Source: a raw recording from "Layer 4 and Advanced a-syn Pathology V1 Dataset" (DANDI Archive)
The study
Alpha-synuclein preformed fibrils, which seed Lewy-like aggregates, were injected into mouse primary visual cortex (V1), and neuronal calcium was imaged there in vivo months later.

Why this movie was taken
It is one of many runs collected to follow activity, mainly of layer 4 neurons, 3-6 months after injection. This is live Scnn1a-Cre:GCaMP8s mouse 1844 at 3 months; the file does not say whether it received fibrils or was a control. The run is labelled DG, read as drifting gratings; stimulus times are not stored. Two-photon imaging of GCaMP8s, targeted mainly to layer 4 excitatory neurons, which brightens when they fire; it does not label aggregates. Left: fluorescence, fixed contrast. Right: same field, dF/F against each pixel's 30th percentile in this clip, black 0% to white +95%; fine speckle is noise and embossed edges are tissue motion. The clip is an excerpt (raw frames 444-1043 of 1500, recorded at 10 Hz), 4 frames averaged, so 0.4 s per frame, 0-59.6 s. Frames were rigidly aligned and smoothed; bleaching was not corrected. Depth and scale are not recorded; the view may be rotated or mirrored. Nobody chose it for its content, so it may be uneventful.

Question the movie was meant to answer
Which cells, if any, change in calcium signal during the visual stimulation run, when, and are the changes isolated or shared between cells?

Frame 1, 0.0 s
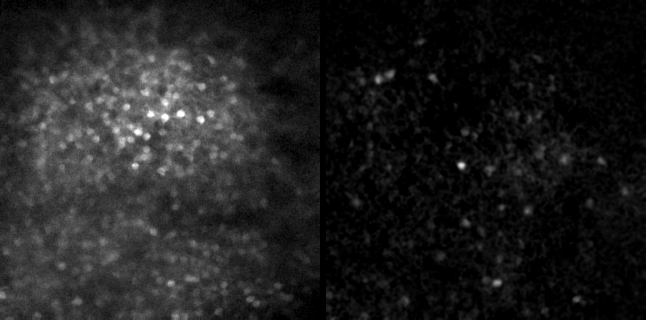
Layer 4 excitatory neurons in V1 are the main receivers of visual input from the thalamus, which they pass on to other cortical layers. When one fires, calcium enters through voltage-gated channels and binds GCaMP8s, so its soma brightens within a fraction of a second and fades as calcium is cleared. In other mouse V1 work, drifting gratings drive cells according to orientation, direction and spatial frequency, and differently tuned neighbours are intermingled, so any one grating usually recruits a scattered subset. This run tests whether such responses occur here and whether cells share them. Fibril-seeded aggregates could disturb that activity, but this mouse's treatment is unknown and the aggregates are unlabelled.

At the start, the population is mostly quiet, with sparse activity. Many somata crowd one patch and fewer lie in a second, across a dimmer band that may reflect vessel shadow or uneven labelling or depth. One neuron at the edge of the dense patch is strongly elevated above its own baseline, another in the sparser patch moderately so, and a neighbouring pair and several scattered cells weakly. The brightest somata in raw fluorescence are mostly not elevated, so their brightness probably reflects indicator level or resting calcium. One frame cannot separate evoked from spontaneous firing.

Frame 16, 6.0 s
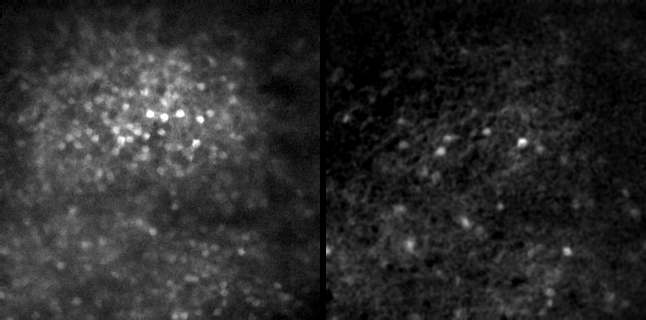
Layer 4 activity first drops across the whole field, then returns in small sets of neurons, each firing on its own schedule. The neuron that was strongest at the start fades over about 1.6 s as its calcium is cleared, while a cell in the sparser patch rises by 0.8 s and declines more slowly. At 1.2-1.6 s the general glow falls by nearly a fifth and only those two somata stand out. Both patches stay sharp, so shared axons and dendrites (neuropil) probably went quiet. As the glow recovers from 2.0 s, several well-separated cells switch on together near 2.4 s, led by one between the patches that peaks near 2.8 s and then decays. A dense-patch neuron rises from 3.6 s, is strong at 4.0-4.8 s and is down to half or less by 6.0 s, when two other dense-patch cells lead. Declines lasting seconds probably reflect bursts or continued firing: in mouse V1, GCaMP8-family responses fall within a fraction of a second after a stimulus ends, though the 8s form is the slowest (PMC10060165).

A lull followed by grouped onsets fits a stimulus going off and on, but one such sequence could also be spontaneous. The haze at 4.0 s comes with softened somata, so movement contributes there; at 3.2 and 6.0 s shared neuropil activity is the likelier source.

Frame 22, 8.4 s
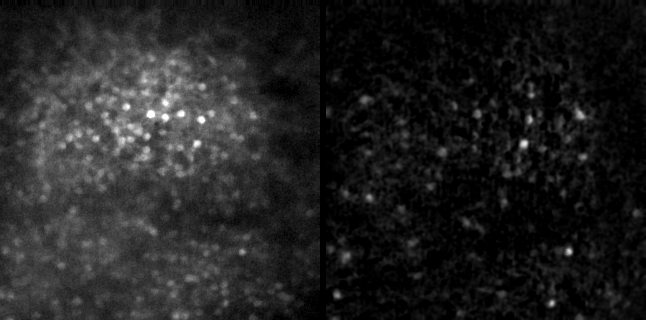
Two layer 4 neurons, one at the edge of the dense patch and one in the sparser patch, stay active together while their neighbours change. The dense-patch cell, already among the strongest at 6.0 s, climbs to a maximum near 7.6-8.0 s; the other builds from a moderate level by 6.8 s and holds through 8.0 s. Such plateaus outlast a single GCaMP8s transient, so both probably fire repeatedly. A third neuron, at the far side of the sparser patch, rises from 6.8 s, peaks around 7.2-7.6 s and then declines, and a dense-patch cell is raised from 7.2 to 8.0 s. Meanwhile, several cells active at 6.0 s gradually fade.

The glow between the somata also swells across the whole field, peaking near 7.2 s, so the neuropil probably shares one rise in input. Only scattered somata follow it strongly, with staggered onsets, which fits a common drive that each cell filters through its own tuning. At 8.4 s the glow and most active cells dim together as that drive fades; slight movement then leaves the small new spots unconvincing as responses.

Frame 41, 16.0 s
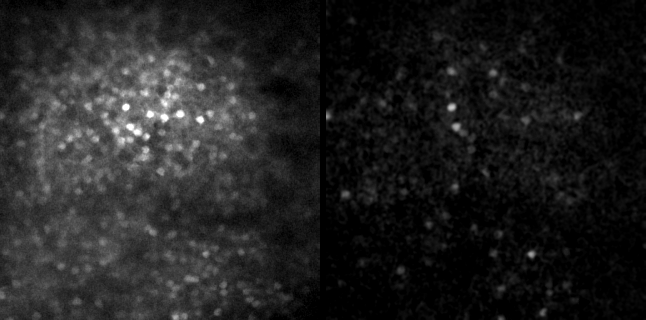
Layer 4 activity now widens into a partly shared episode. By 9.6 s about ten scattered neurons are elevated together, including two at the dense patch's outer edge, an adjacent pair, and one of the brightest somata. A sparser-patch neuron already active at 8.4 s also strengthens. Movement softens the image at 8.8-9.2 s, so the rise probably looks more abrupt than it was.

The group then decays at different rates. The bright soma is down to about a third by 10.8 s, while the strongest member of the pair and the outer-edge cells are still near half height at 12.0 s and fade only by 13.2 s. A different dense-patch neuron peaks at 12.0-12.4 s and is still raised at 13.6 s. By 14.8 s the lead passes to another small dense-patch cluster, whose two strongest neighbours stay active at 16.0 s.

These handovers suggest subsets sharing drive, perhaps similarly tuned cells answering one grating, though spontaneous co-firing remains possible. The whole background falls from 12.8 to 13.6 s and is high again by 14.4 s. The same cells stay sharp through the dip, so a lull in shared neuropil activity is likelier than a focus shift, though it also makes weak cells look quieter.

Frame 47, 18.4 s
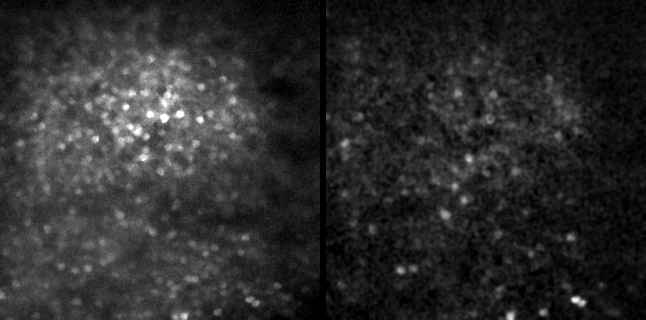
Layer 4 activity passes from the dense-patch cluster to neurons in the sparser patch and between the patches. The cluster's cells fade over about 1 s after 16.0 s, as expected if firing slows and calcium is cleared. Meanwhile an adjacent sparser-patch pair brightens together by 16.4-16.8 s and stays raised through 18.4 s, and a neuron between the patches switches on at 16.8 s and holds, so these cells probably keep firing.

A second wave follows. At 17.6 s a neuron at the far edge of the sparser patch jumps to become the strongest responder, and its immediate neighbour joins by 18.0-18.4 s. Several neurons along the dense patch's inner margin also rise one after another. Shared input or similar tuning could link these neighbours, but light spilling between touching somata could exaggerate their pairing.

The background falls at 16.4-17.2 s, then rises through 18.4 s, mostly over the dense patch. The tissue stays still and sharp throughout, so this is probably neuropil: axons and dendrites shared by many cells grow active as the new wave of somata begins. The weakest soma rises there still carry some of this surrounding signal.

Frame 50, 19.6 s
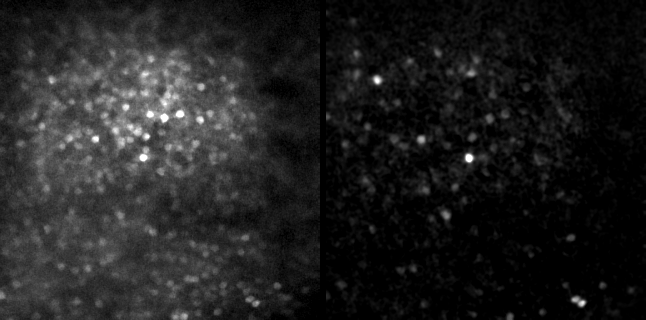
Activity in layer 4 shifts back to the dense patch, where three well-separated neurons switch on in sequence. The inner-margin cell, only moderately raised at 18.4 s, jumps by 18.8 s to become one of the strongest responders and holds through 19.6 s. A second cell rises at 18.8 s, peaks near 19.2 s and starts to fade. A third, toward the outer edge, is about half raised at 18.8 s and strong from 19.2 s. The first probably keeps firing, since one brief burst should already be decaying.

In the sparser patch, a tightly paired couple stays strongly raised, while a more separated pair and an edge cell fade. Partial overlap with staggered onsets fits a mix of differently tuned cells, or spontaneous firing.

The background peaks at 18.8 s and falls sharply at 19.6 s with the tissue still sharp and in place, so shared neuropil activity is probably subsiding. The strongest somata persist through that fall, which shows that a few cells can outlast the input their neighbours share.

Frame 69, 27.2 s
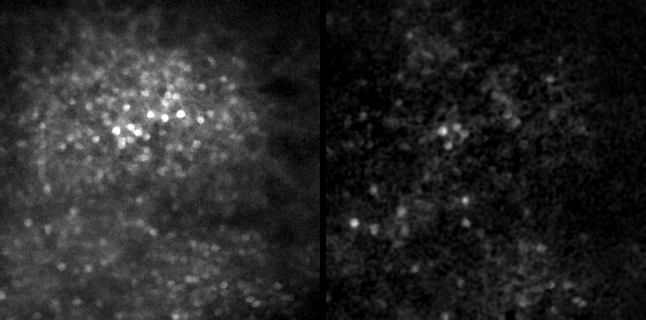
Layer 4 activity continues to turn over, then thins out before a compact dense-patch cluster switches on. The inner-margin neuron decays over several seconds from 19.6 s, while the outer-edge cell falls to about half by 20.8 s. The second cell, which I described as starting to fade, instead surges at 21.6 s and stays strong at 23.2 s, so it probably fired a new burst. The tight sparser-patch couple remains raised until 23.2 s, outlasting several handovers, which suggests sustained or repeated firing.

Two neurons on the dense patch's far side switch on within about 0.4 s of each other, at 22.4-22.8 s, with a small group on its opposite flank. One far-side cell clearly persists at 24.8 s while the other is nearly gone, so close onsets need not mean shared firing duration.

The field-wide signal dips at 21.2 s and more deeply at 25.6 s. With those at 13.6 and 17.2 s, these lulls recur about every 4 s while the cells stay in focus, which suggests that a repeating input, probably the grating sequence, paces the neuropil. Few cells remain raised at 26.0 s. By 27.2 s about four adjacent neurons are elevated, two faintly from 26.0 s, alongside scattered cells between the patches. Common input could recruit them, but neuropil spillover may exaggerate their unity.

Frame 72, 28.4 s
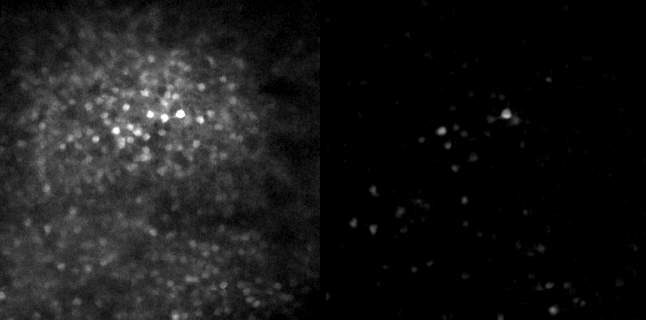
The compact dense-patch cluster separates into individual time courses, which weakens the idea that it fires as one unit. One member surges to its maximum at 27.6 s and is still clearly raised at 28.4 s, while its adjacent partners stay weak. They may share input yet differ in spike output, or simply have caught spillover from the strongest cell.

The lead then passes to one of the brightest somata in raw fluorescence, on the other side of the dense patch, which rises at 28.0 s and is strongest at 28.4 s. High resting brightness therefore does not mark a cell as silent. A neuron between the cluster and the patch margin switches on at 27.6 s and persists, and a sparser-patch cell joins at 28.0 s. The cell far to the side of the gap fades over about 1 s, as expected if its firing slows.

The whole background collapses at 28.4 s while the same cells stay sharp and in place, so the neuropil probably loses its shared input rather than leaving focus. Neuropil light under each soma falls too, which exaggerates the fading, but the bright soma rises against it, so that onset is probably genuine firing.

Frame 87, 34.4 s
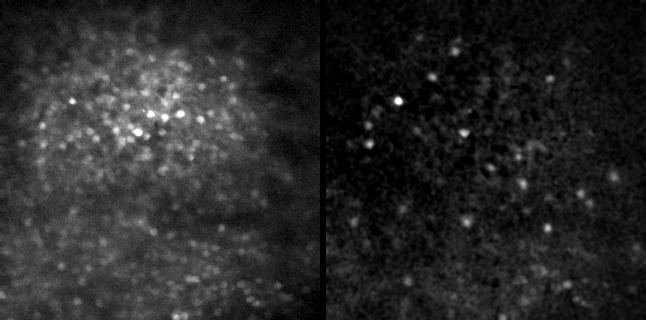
Layer 4 activity drops to a brief lull, then a new, longer-lasting set of neurons takes over. By 29.6 s almost every soma has faded, including the bright one that led at 28.4 s, and only a cell at the far margin of the sparser patch stands out. The whole field is darkest at 29.6 s, 4 s after the dip at 25.6 s, with its cells still sharp. The lull therefore continues the 4 s cadence and probably reflects a pause in shared drive.

As that drive returns, from 30.0-30.4 s, a neuron on the dense patch's flank rises. It is strong by 31.2 s, along with two neighbours at the outer edge and a bright central soma. The flank cell stays strong to 34.4 s despite a shallower background dip at 32.4 s, so it probably keeps firing. The two neighbours also persist, though the upper one weakens.

A neuron at the sparser patch's near edge follows its own course, peaking near 33.6-34.0 s and then declining. By 34.4 s several cells between the patches join. This overlap suggests partly shared drive, but staggered onsets argue against one synchronous event. Rising haze over the sparser patch makes its faint spots uncertain.

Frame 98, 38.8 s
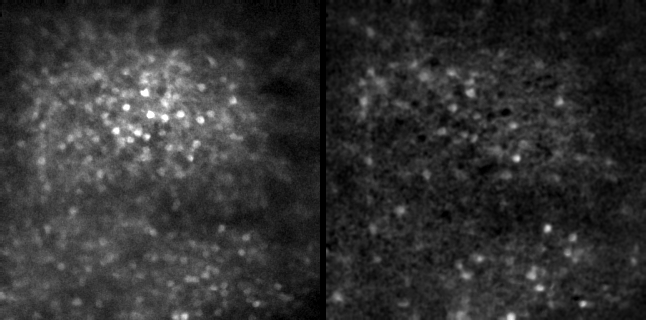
Layer 4 activity moves from the dense patch into the sparser patch, where several neurons become active together. The long-active flank cell fades from 35.2 s and is nearly gone by 37.2 s, probably because its firing slows. A bright central soma declines too, while a neighbour outlasts it through 36.8 s.

In the sparser patch, one member of a close trio rises first at 35.2 s. Its two partners and a separate cell join by 36.0 s, and the trio weakens from 37.2 s. A near-edge neuron stays raised throughout, and a far-margin cell switches on by 36.8 s and persists. A dense-patch inner-margin cell also rises at 36.8 s and holds, while another far-margin cell appears only at 38.0 s. Shared drive to part of the population seems plausible, but different onsets and durations argue against one synchronous event.

The strongest rises survive the background drop at 36.8-37.2 s, supporting real firing. Embossed haze at 38.0-38.8 s suggests tissue motion, leaving many weak dense-patch spots uncertain.

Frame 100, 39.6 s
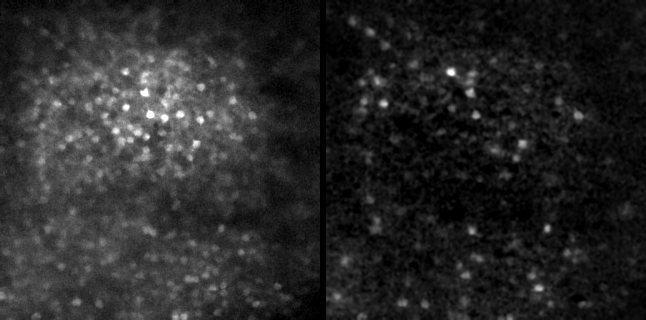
Layer 4 activity swings back into the dense patch as a scattered group of neurons switches on within about 0.4-0.8 s. An outer-edge cell, already about half raised at 38.8 s, is the strongest responder by 39.2 s and stays strong at 39.6 s. A flank cell and one of the brightest central somata also rise by 39.2 s, and a neuron at the opposite side edge stands out by 39.6 s. At the inner margin, the previously active cell fades while its close neighbour brightens, so adjacent neurons can be driven separately.

In the sparser patch, two far-margin cells drop out, but a near-edge neuron and another far-margin cell remain raised, probably through continued firing. A second near-edge neuron joins by 39.6 s.

These clustered onsets in separated cells suggest shared drive to a new subset, such as a grating change, though spontaneous co-firing remains possible. The background falls at 39.6 s, so the onsets are probably real, while the fading of weak cells is exaggerated.

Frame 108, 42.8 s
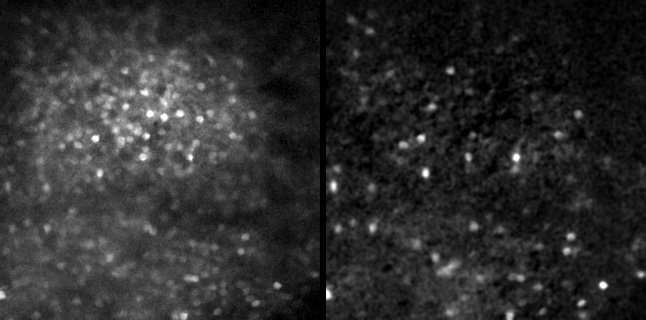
Layer 4 activity turns over again, as the set that came on near 39.2 s decays at different rates and a new one builds over about 2 s. The central bright soma and flank cell fade first. The side-edge cell peaks at 40.0 s and declines more slowly, while the outer-edge cell stays strong to 41.2 s before weakening, so a near-shared onset again did not mean shared firing duration.

Far-margin cells of the sparser patch lead the new set at 40.8 s. At the dense patch's inner margin, the neighbour that led at 39.6 s fades and its adjacent cell climbs to a strong level by 42.4 s. A second neuron near that margin rises from 41.2 s and holds, and an adjacent pair joins by 42.4 s. Another far-margin cell, on by 41.6 s, persists too.

Staggered recruitment across both patches suggests partly shared drive with individual gain or tuning. The background rise at 40.0 s and drop at 40.8-41.2 s exaggerate weak changes, but the strongest onsets begin during that drop, so they are probably real firing.

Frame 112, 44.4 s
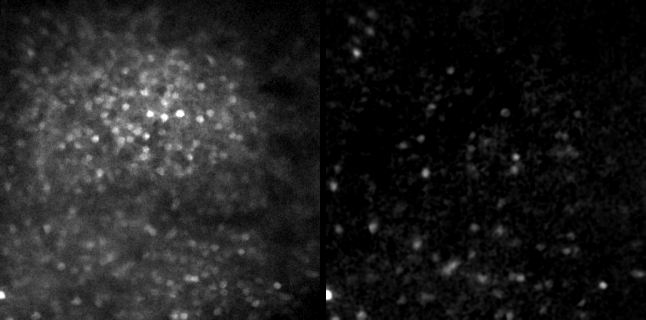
Layer 4 activity runs down over this interval, with most of the recent set decaying and few neurons replacing it. The two strongest dense-patch cells, at and near the inner margin, hold until about 43.2 s and then weaken steadily, as expected if firing slows and calcium is cleared. The adjacent pair also fades, but its initially stronger member declines faster, so these neighbours do not share an identical time course.

One new onset stands out: a neuron at the dense patch's outer edge jumps by 43.2 s and decays slowly while the others are already falling. In the sparser patch, a cell at the side edge stays very strong to 44.4 s, probably through continued firing, while another far-margin cell holds to 44.0 s before weakening.

The gradual loss fits a shared drive ending, such as a grating going off, though spontaneous lulls could look alike. Background drops at 43.6 and 44.4 s exaggerate the fading. A few sparser-patch somata persist through them, so their activity is probably real.

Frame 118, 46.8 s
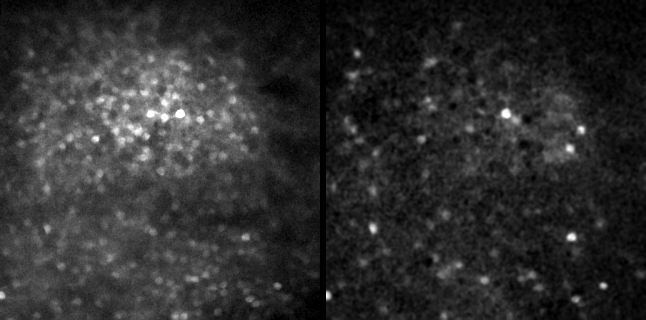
Layer 4 activity reaches another lull, then a few well-separated neurons build up over 1-2 s. The dense-patch cells left from the last set keep fading. At 45.2 s a whole-field drop of nearly a fifth hides weak signals, yet a neuron between the patches, on from 44.8 s, stands out before fading by 46.4 s. Another cell between the patches stays raised throughout, while the very strong side-edge cell declines after 45.6 s; both probably fired repeatedly.

The new set begins at 45.6 s with one of the brightest central somata and a dense-patch flank cell, which climb through 46.8 s. A near-edge sparser-patch neuron switches on by 46.0 s and strengthens, and a second flank cell becomes strong only at 46.8 s. These gradual climbs suggest calcium building up during continued firing. They begin just after a lull that falls 16 s, or four of the 4 s cycles, after the one at 29.6 s, so a new grating is a plausible trigger, though not a recorded one.

The background also rises to 46.8 s, inflating the increases. Several soma-sized dark spots within the haze, with the tissue held still, suggest active neuropil around quiet cells.

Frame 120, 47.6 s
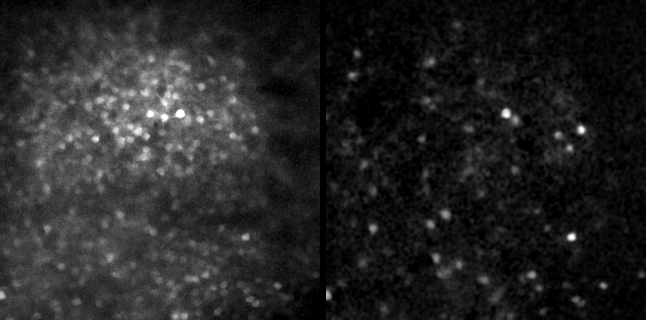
Layer 4 keeps a core of active neurons while smaller members of the set come and go. The bright central soma, a dense-patch flank cell and the near-edge sparser-patch neuron stay strong throughout, so they probably continue firing rather than decaying from one burst. The other flank cell weakens steadily from 46.8 s, while a neighbour between these two flank cells emerges at 47.2 s and is clear by 47.6 s. Even within this small group, then, the cells follow separate time courses.

Between the patches, one neuron strengthens by 47.2 s and its close neighbour becomes clearer by 47.6 s, while the previously strong cell farther to the side fades. Shared input to the new pair is possible, although their peaks differ slightly.

The whole background falls modestly at 47.6 s with the tissue still in place, probably through reduced neuropil activity. The new flank cell rises against this drop, so its onset is probably real firing, whereas the fading elsewhere is somewhat exaggerated. Persistent drive from one grating fits the stable core, but so does sustained spontaneous firing.

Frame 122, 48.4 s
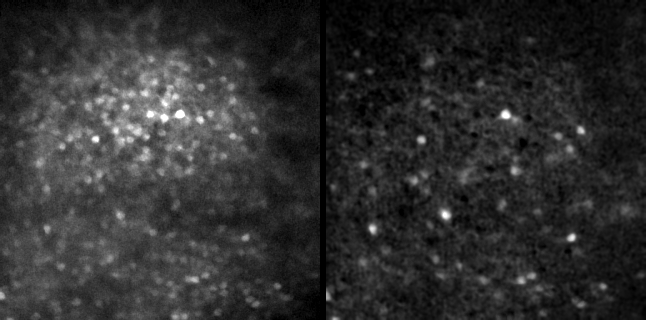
Layer 4 activity shifts away from the flank of the dense patch and toward the gap between the patches. One neuron there climbs steadily from 47.6 to 48.4 s, while its close neighbour fades almost completely. Their apparent pairing at 47.6 s was therefore brief, and they probably differ in firing duration or tuning. The side cell between the patches, fading in my last note, brightens again by 48.4 s, which suggests a new burst.

In the dense patch, a previously faint neuron rises through 48.0 s and is clear by 48.4 s, and an inner-margin cell also strengthens. The bright central soma holds, probably through continued firing, but the strong flank cell and the near-edge sparser-patch neuron weaken, so the core I called stable is breaking up. In the sparser patch, one cell switches on beside an already active neighbour at 48.0 s while others fade.

The background rises slightly, so these declines are probably real. Textured haze at 48.4 s leaves the faintest new spots uncertain.

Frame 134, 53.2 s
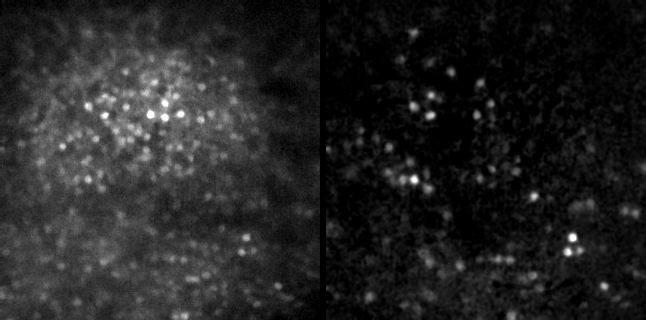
Layer 4 activity thins as the old set decays, then rebuilds into a broad, partly shared episode. The bright central soma weakens by 49.2 s and the strong gap neuron by 49.6-50.0 s. A different bright central soma then leads at 50.8-51.6 s and fades, while a far-margin cell in the sparser patch, strong from 49.2 s, outlasts it.

At the dense patch's inner margin, one neuron leads until 50.8 s. Its adjacent neighbour takes over by 51.2-51.6 s and keeps its signal to 53.2 s, when several nearby cells are active. A row of sparser-patch cells brightens together at 51.6 s, then slowly fades.

Recruitment is heaviest at 52.0-52.8 s. A dense-patch flank cell is clear by 52.0 s, and its neighbours and an inner-margin cell peak together at 52.8 s, easing by 53.2 s. The near-edge sparser-patch neuron surges last, within a close trio whose members rose at different times. Near 52.8 s more somata stand above their surroundings than at any earlier moment of the clip, roughly twice the number at 49.2 s. They also outlast the background drop at 53.2 s, so many of these rises are probably real firing. Shared drive, perhaps a new grating, is plausible, but spontaneous co-firing would look similar.

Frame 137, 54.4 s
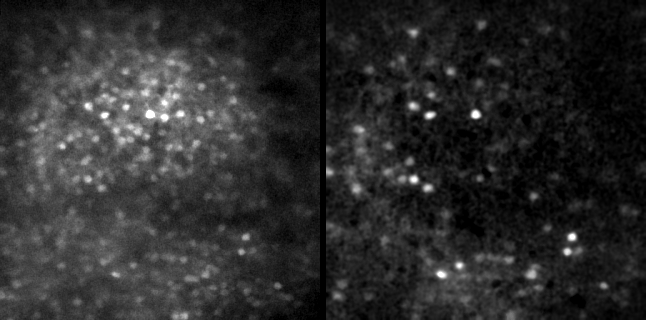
Layer 4 keeps much of its shared episode going while recruiting a few more neurons, mainly by 53.6-54.0 s. At the dense patch's inner margin, the leading neuron stays strong throughout. Its adjacent partner surges at 53.6 s and then eases, so it probably fired a brief extra burst beside a steadily firing cell. One of the brightest central somata climbs from moderate to very strong by 54.0 s and holds, while two neighbours beyond it fade.

In the sparser patch, one weakly active neuron jumps at 53.6 s, and a nearby quiet one switches on, overtaking it by 54.0 s. Two members of the near-edge trio remain strong, but a cell between the patches and a far-margin cell weaken.

This persistence strengthens the case that the 53.2 s rises were real firing, probably sustained by shared drive, although each cell keeps its own time course. Background haze returns at 54.4 s, leaving new spots along the dense patch's side edge uncertain.

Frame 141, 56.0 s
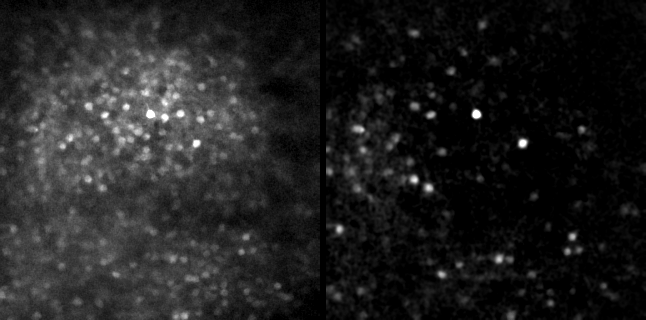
Layer 4 activity narrows as the shared episode runs down, while a few separate neurons switch on. A neuron on the dense patch's inner side is about half raised at 54.8 s and becomes one of the two strongest responders by 55.2 s. It stays there at 56.0 s beside the still-strong central bright soma, so both probably keep firing. A cell between the patches at the side edge also strengthens by 55.2 s and holds, as does one member of the sparser-patch row. A cell at the dense patch's opposite side edge peaks at 55.2 s, then fades.

The two sparser-patch cells that jumped near 53.6 s weaken by 54.8 s, and the near-edge trio declines more slowly. At the inner margin, the partner I described as easing strengthens again by 56.0 s, probably through another burst.

Shared drive may be ending while differently tuned cells take over, but spontaneous turnover fits too. Movement softens the image at 54.8-55.2 s, and the background haze then drops by 56.0 s, exaggerating the fading; the new strong cells persist through it, supporting real firing.

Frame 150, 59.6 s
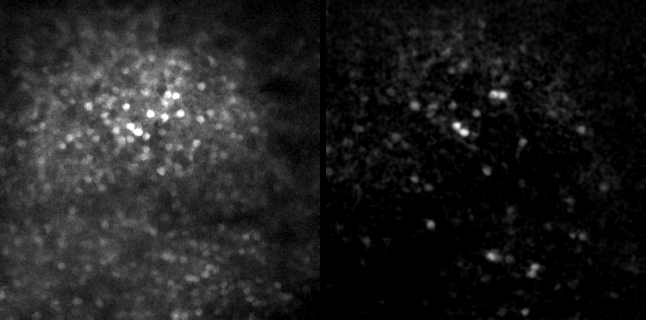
Layer 4 drops into a deep lull, then switches to a new set dominated by two adjacent pairs in the dense patch. The old set dims from 56.8 s without new recruits. The central bright soma holds to 57.6 s, probably through continued firing, while the inner-side cell and inner-margin neighbours decline steadily. The whole field is darkest at 57.2 s, by about a fifth, yet stays in focus, so neuropil and somata probably lose input together.

Onsets restart together at 58.0 s. By 58.4 s the central soma has weakened and a previously quiet adjacent pair is very strong. In a second pair, one member is already strong and its partner joins by 59.2 s. Two spots in the sparser patch and a cell between the patches become clear by 59.2 s, and both pairs persist at 59.6 s. Bright, touching somata may share some spilled light, but the separate onsets in the second pair show distinct cells.

This lull again fits the 4 s cadence. Across the clip the active set also changes fastest during each recovery, so a repeating input, most likely the gratings, probably paces the turnover. Strong responses stay confined to small, shifting subsets. Without stimulus times, no single cell's rise can be called evoked, nor can any effect of fibrils be judged.

